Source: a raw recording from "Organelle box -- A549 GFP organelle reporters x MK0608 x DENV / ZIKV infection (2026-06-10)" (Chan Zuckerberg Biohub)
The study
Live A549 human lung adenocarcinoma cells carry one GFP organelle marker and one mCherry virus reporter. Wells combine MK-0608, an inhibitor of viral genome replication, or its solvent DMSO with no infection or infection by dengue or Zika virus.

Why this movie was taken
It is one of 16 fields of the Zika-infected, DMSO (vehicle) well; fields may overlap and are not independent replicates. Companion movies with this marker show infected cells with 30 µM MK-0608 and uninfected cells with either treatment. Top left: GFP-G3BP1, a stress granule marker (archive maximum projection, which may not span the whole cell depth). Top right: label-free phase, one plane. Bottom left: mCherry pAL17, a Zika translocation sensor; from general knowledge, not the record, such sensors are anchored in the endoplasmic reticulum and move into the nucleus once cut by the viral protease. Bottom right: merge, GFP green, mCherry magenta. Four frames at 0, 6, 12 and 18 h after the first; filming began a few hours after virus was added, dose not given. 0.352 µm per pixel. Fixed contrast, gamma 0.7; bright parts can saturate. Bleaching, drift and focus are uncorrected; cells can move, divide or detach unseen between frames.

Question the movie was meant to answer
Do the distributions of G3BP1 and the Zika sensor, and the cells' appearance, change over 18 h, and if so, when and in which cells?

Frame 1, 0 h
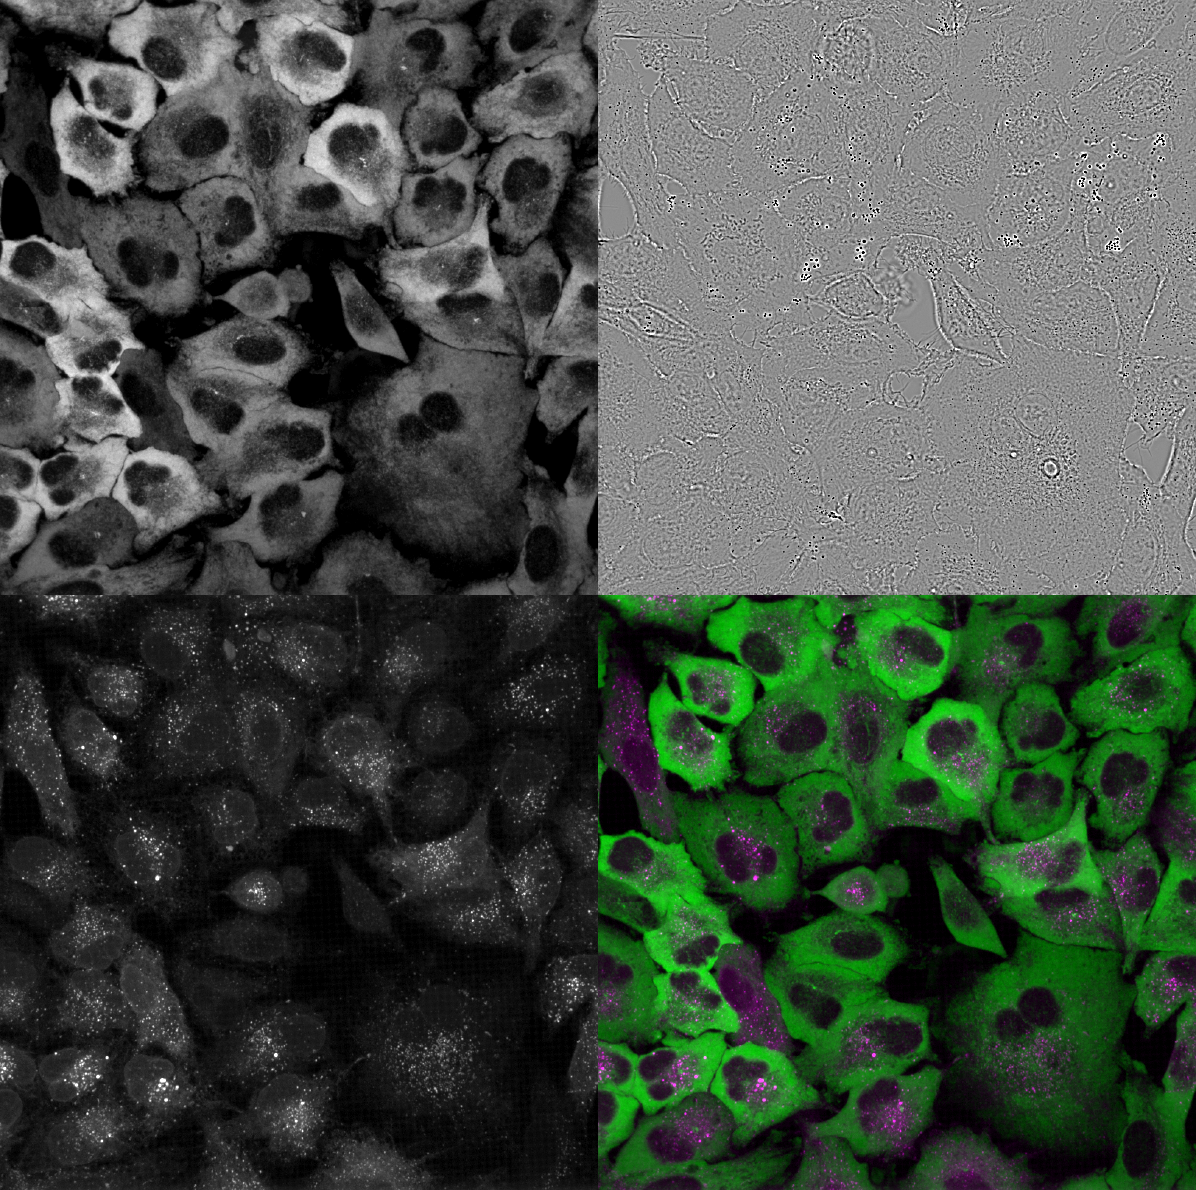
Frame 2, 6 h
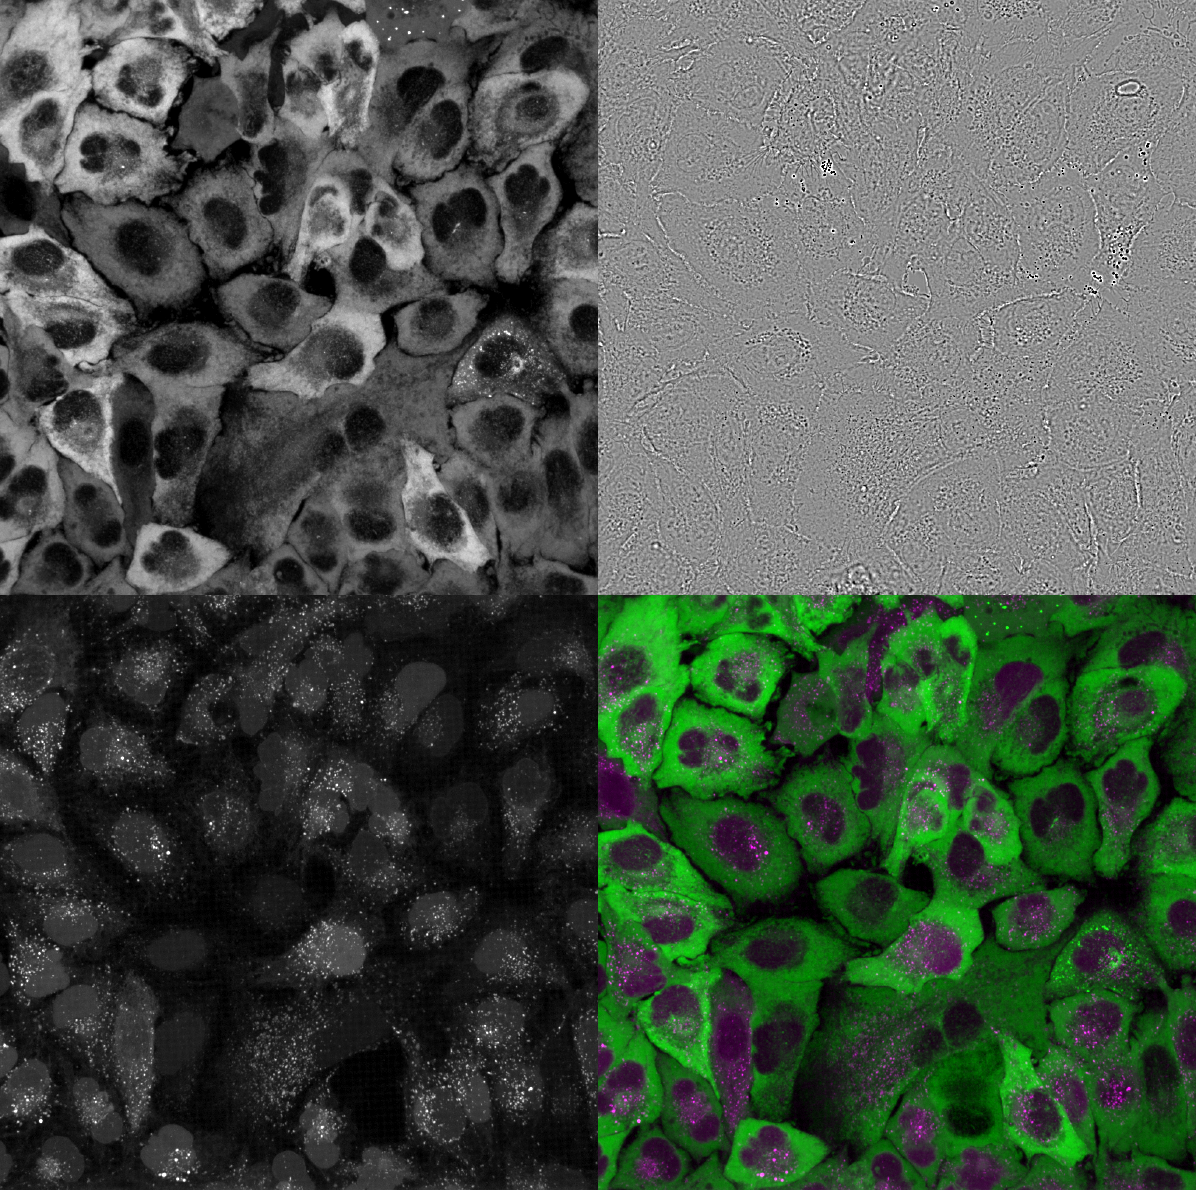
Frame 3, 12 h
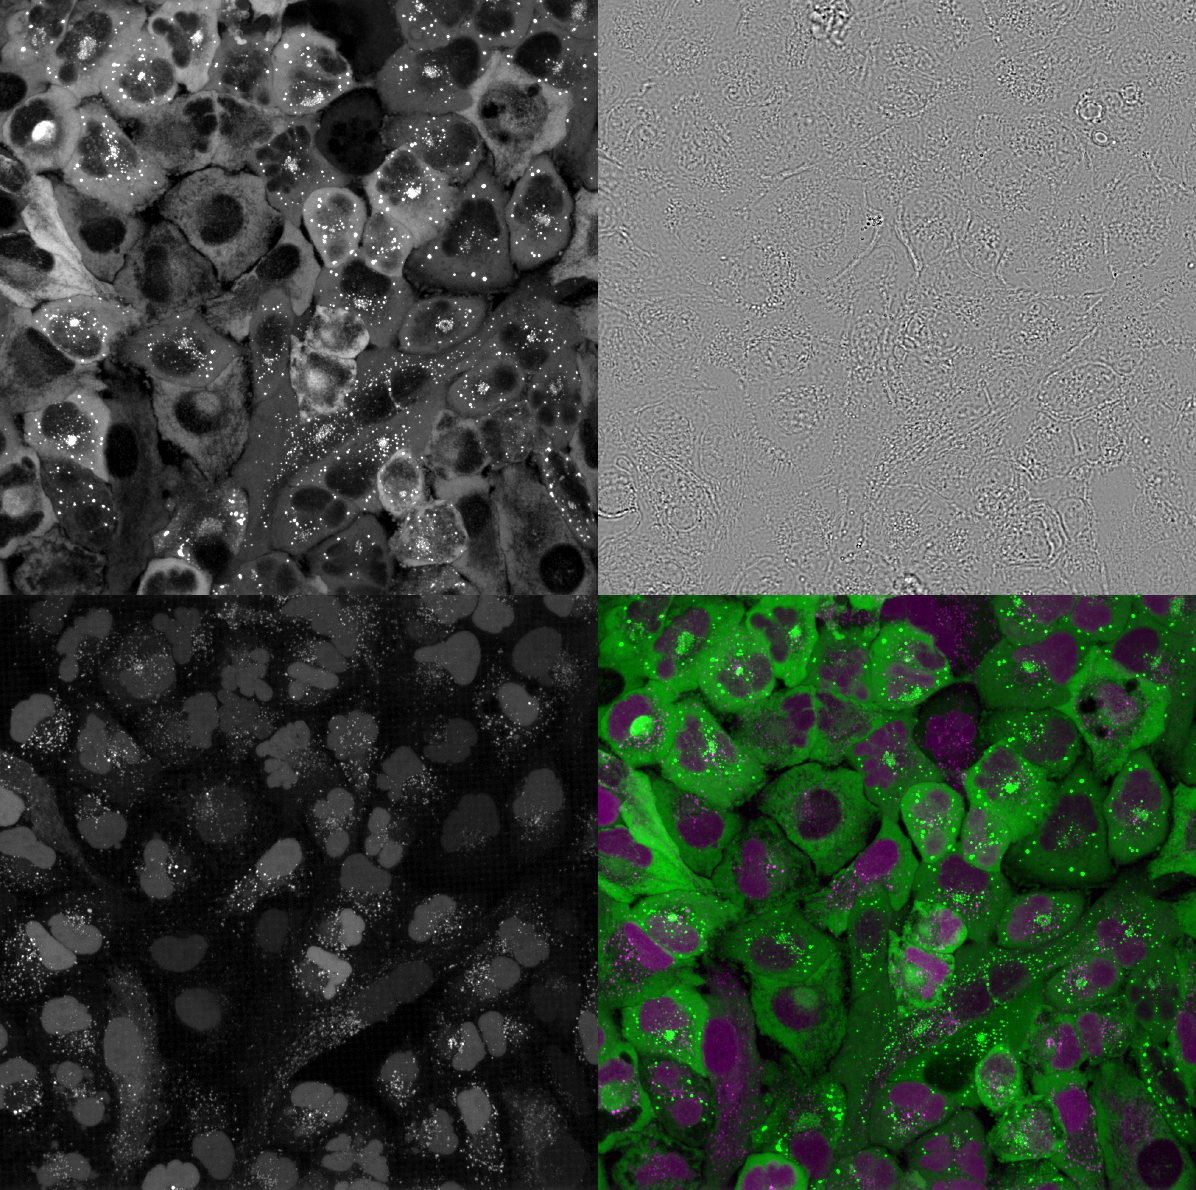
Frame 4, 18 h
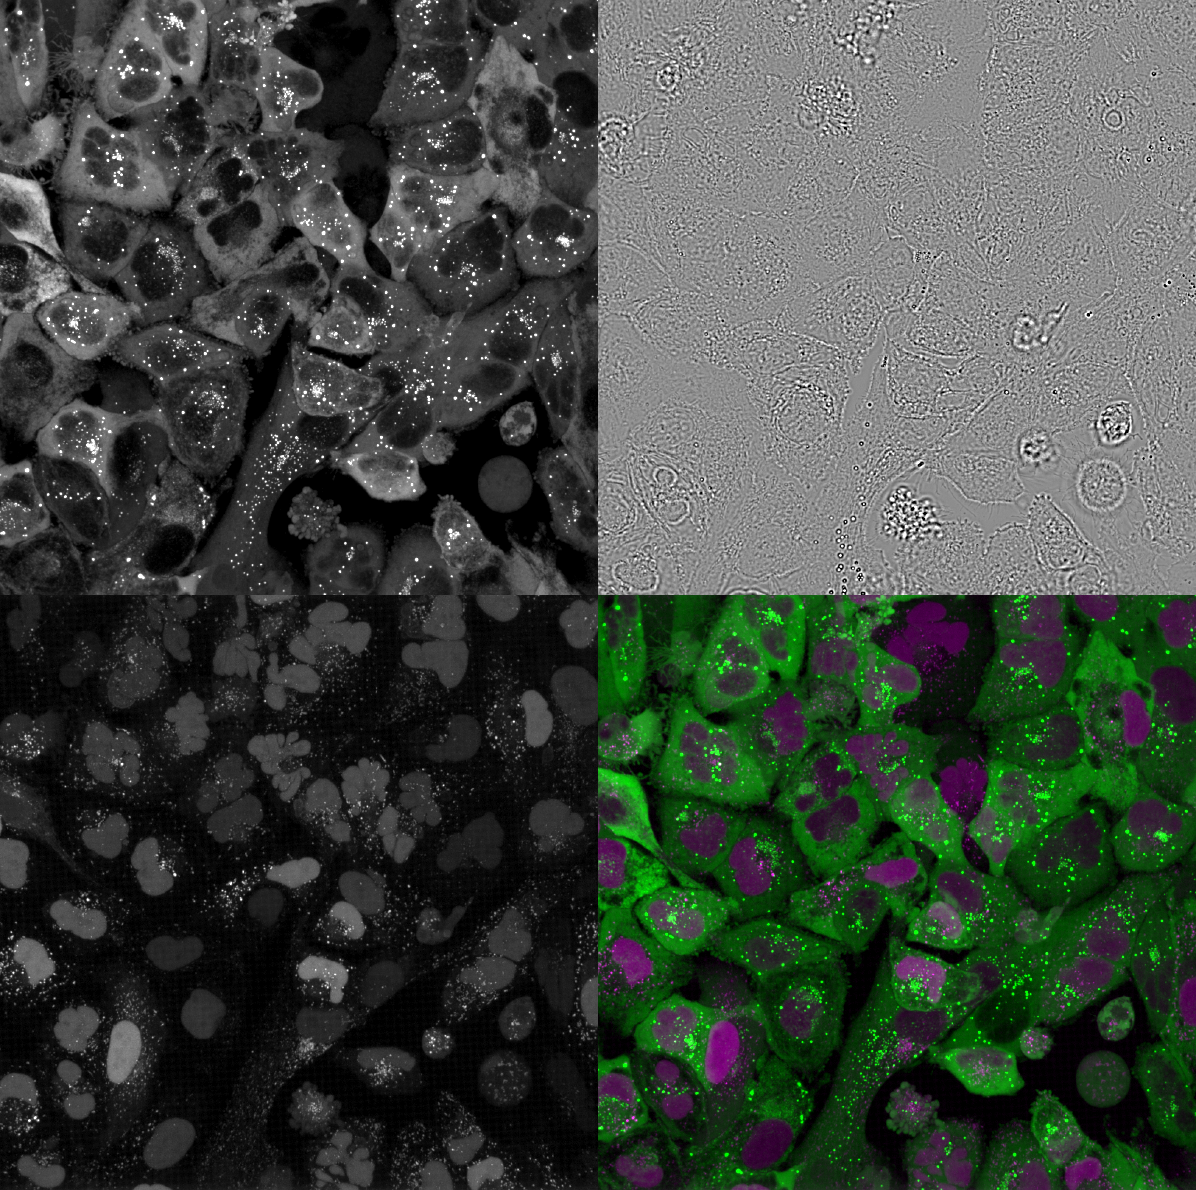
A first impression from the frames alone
A smooth nucleus-indenting G3BP1 dome may be an early stage of the clustered foci. Seen: at 12 h a few cells without foci have a smooth dome indenting the nucleus, and in at least one of them clustered foci occupy that place at 18 h. At 6 h two neighbouring bright cells have G3BP1-rich areas partly enclosed by curved dark nuclei, and cells in about the same place carry foci at 12 h, although their identity is uncertain. Known: flavivirus replication membranes can gather as a juxtanuclear body. Inference: G3BP1 may first fill or surround a replication compartment diffusely and then condense within it, which differs from granules nucleating throughout the cytoplasm.

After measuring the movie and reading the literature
Smooth G3BP1 bodies dent nuclei in Zika-infected cells
In Zika-infected cells a stress granule protein can show as a smooth ball or ring that presses into the nucleus, and granules sometimes appear there within six hours, but cells without the ball gained granules about as often, so it is not shown to be where granules begin.

The key test came out against a specific precursor. If smooth G3BP1 domes were where clustered foci begin, dome cells should gain foci more often than comparable cells. Of 11 dome or dome-like cells judged from 12 to 18 h, 6 gained clustered foci; of about 16 judged foci-free, dome-free cells whose nuclei already held the viral sensor, about 8 had foci at 18 h. Looking backward, about 11 newly clustered cells had no clear dome six hours earlier, against 2 that did. These cells were chosen and scored by eye without blinding, and a stage shorter than six hours would be missed.

The domes themselves are real. Zika builds an endoplasmic-reticulum compartment beside the nucleus, often a ball or torus that dents it. Four main-movie cells at 12 h show a smooth G3BP1 body pressed into a sensor-positive nucleus; three have foci there at 18 h and one only faint granularity. In shuffled scoring, 25 of 280 candidates from three infected DMSO fields were firm, against 0 of 298 from one MK-0608 and two uninfected fields; none were at 0 h. Counting uncertain tiles gives 40 against 2. Scoring was not perfectly blind, three firm tiles were already granular, and the infected fields share one well. The 6 h pair does not hold up: its enclosed zone is dim, and similar nuclei occur in controls.

Fates were mixed. Of 13 distinct cells, 6 gained clustered foci, 1 faint granules, 3 became dense lumps or rings without scattered foci, 1 stayed smooth from 6 to 18 h, and 2 could not be judged; another cell was lost.

Projection could contribute: ordinary cytoplasm filling a nuclear dent would look bright against a dark nucleus, and I could not show enrichment over cytoplasm. It does not readily explain rings or the lack of firm domes in controls. Averaging was not involved.

My reading, inferred, is G3BP1-containing cytoplasm in or around the replication compartment; no ER, dsRNA or viral protein was imaged. The nearest paper opened reports G3BP1 with Zika dsRNA in fixed Huh7 cells; another saw no G3BP1 enrichment in replication organelles of RNase L knockout A549 cells. The record mentions none of this. What remains new is the live timing and mixed fates, within openly licensed papers searched.

Deciding test: z-stacks every 10-20 minutes, then dsRNA, NS3, ER, centrosome and endogenous G3BP1 in the same cells.

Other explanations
1. Shared place and shared infection stage, not sequence: about 60%. For: foci arise equally often without a dome and mostly without a visible one before. Against: a stage shorter than 6 h would be missed.
2. Ordinary-density cytoplasm filling a nuclear dent, seen by projection against a dark nucleus: about 20% as the whole explanation. For: no z-stack, enrichment over cytoplasm unmeasured, some domes no brighter than outer cytoplasm, notched nuclei also in uninfected cells. Against: 0 of 298 control candidates were firm; rings; late bodies visibly brighter than their cytoplasm.
3. A separate outcome in which G3BP1 stays in the body rather than in scattered granules: about 25%, compatible with 1. For: 3 dense lumps and 1 persistent dome of 13. Against: 6 of 13 gained foci.
4. GFP-G3BP1 expression or dying cells: about 10%. Against: absent from control fields with the same marker; most dome cells persist. Not excluded, as endogenous G3BP1 was not imaged.

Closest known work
Nearest, PMC6613768 (opened): Huh7 cells fixed one day after Zika infection; G3BP1 diffuse in mock cells, strongly colocalised with dsRNA, and present in isolated replication complexes. Same: G3BP1 at Zika replication sites. Differs: fixed, other cell line, no nucleus-denting body or time order in the passages read. Left as new: live timing of a smooth nucleus-denting G3BP1 body and its mixed fates.
PMC8699624 (opened): Zika viroplasm is a juxtanuclear torus (60%) or sphere (19%) at 24 h, with bean-shaped nucleus and centrosome in its core. Differs: SNB19 cells; no G3BP1 in the passages read.
PMC10754076 (opened in part): live ER clusters converge into a perinuclear main replication compartment; no G3BP1 in the passages returned.
PMC13517270 (opened in part): NS3 alone builds a similar structure; torus formation differs between strains.
PMC10830107 (opened): A549 RNase L knockout cells, 24 h; about 10% of Zika-infected cells have stress granules and G3BP1 did NOT enrich in replication organelles. Conflicts with the enriched-body reading.
PMC11962251 (review, opened in part): flaviviruses recruit G3BP1 to replication sites, citing PMC6613768.
PMC5066959 (abstract only): rabies stress granules close to viral factories; different virus.

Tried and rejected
First blob detector: about 40-140 hits per frame in every condition, useless for comparison. Stricter detector: counts also similar between conditions, dominated by cytoplasm between nuclei; used only to supply tiles for shuffled scoring. It missed the edge dome and drops very small ones. Nuclear-sensor measure: medians 0.109 at domes against 0.055 (MK-0608) and 0.059 (uninfected), but the nucleus-to-centre ratio did not separate conditions (1.5 against 2.0 and 1.4); masks were poor, so not relied on. The MK-0608 field's low nuclear signal means absence of domes there may only reflect little productive infection. The 6 h crescent pair was rejected as a dome. After the check I ran the base-rate test; it did not favour the precursor claim, and I lowered its probability. Uninfected+MK-0608 was not opened.

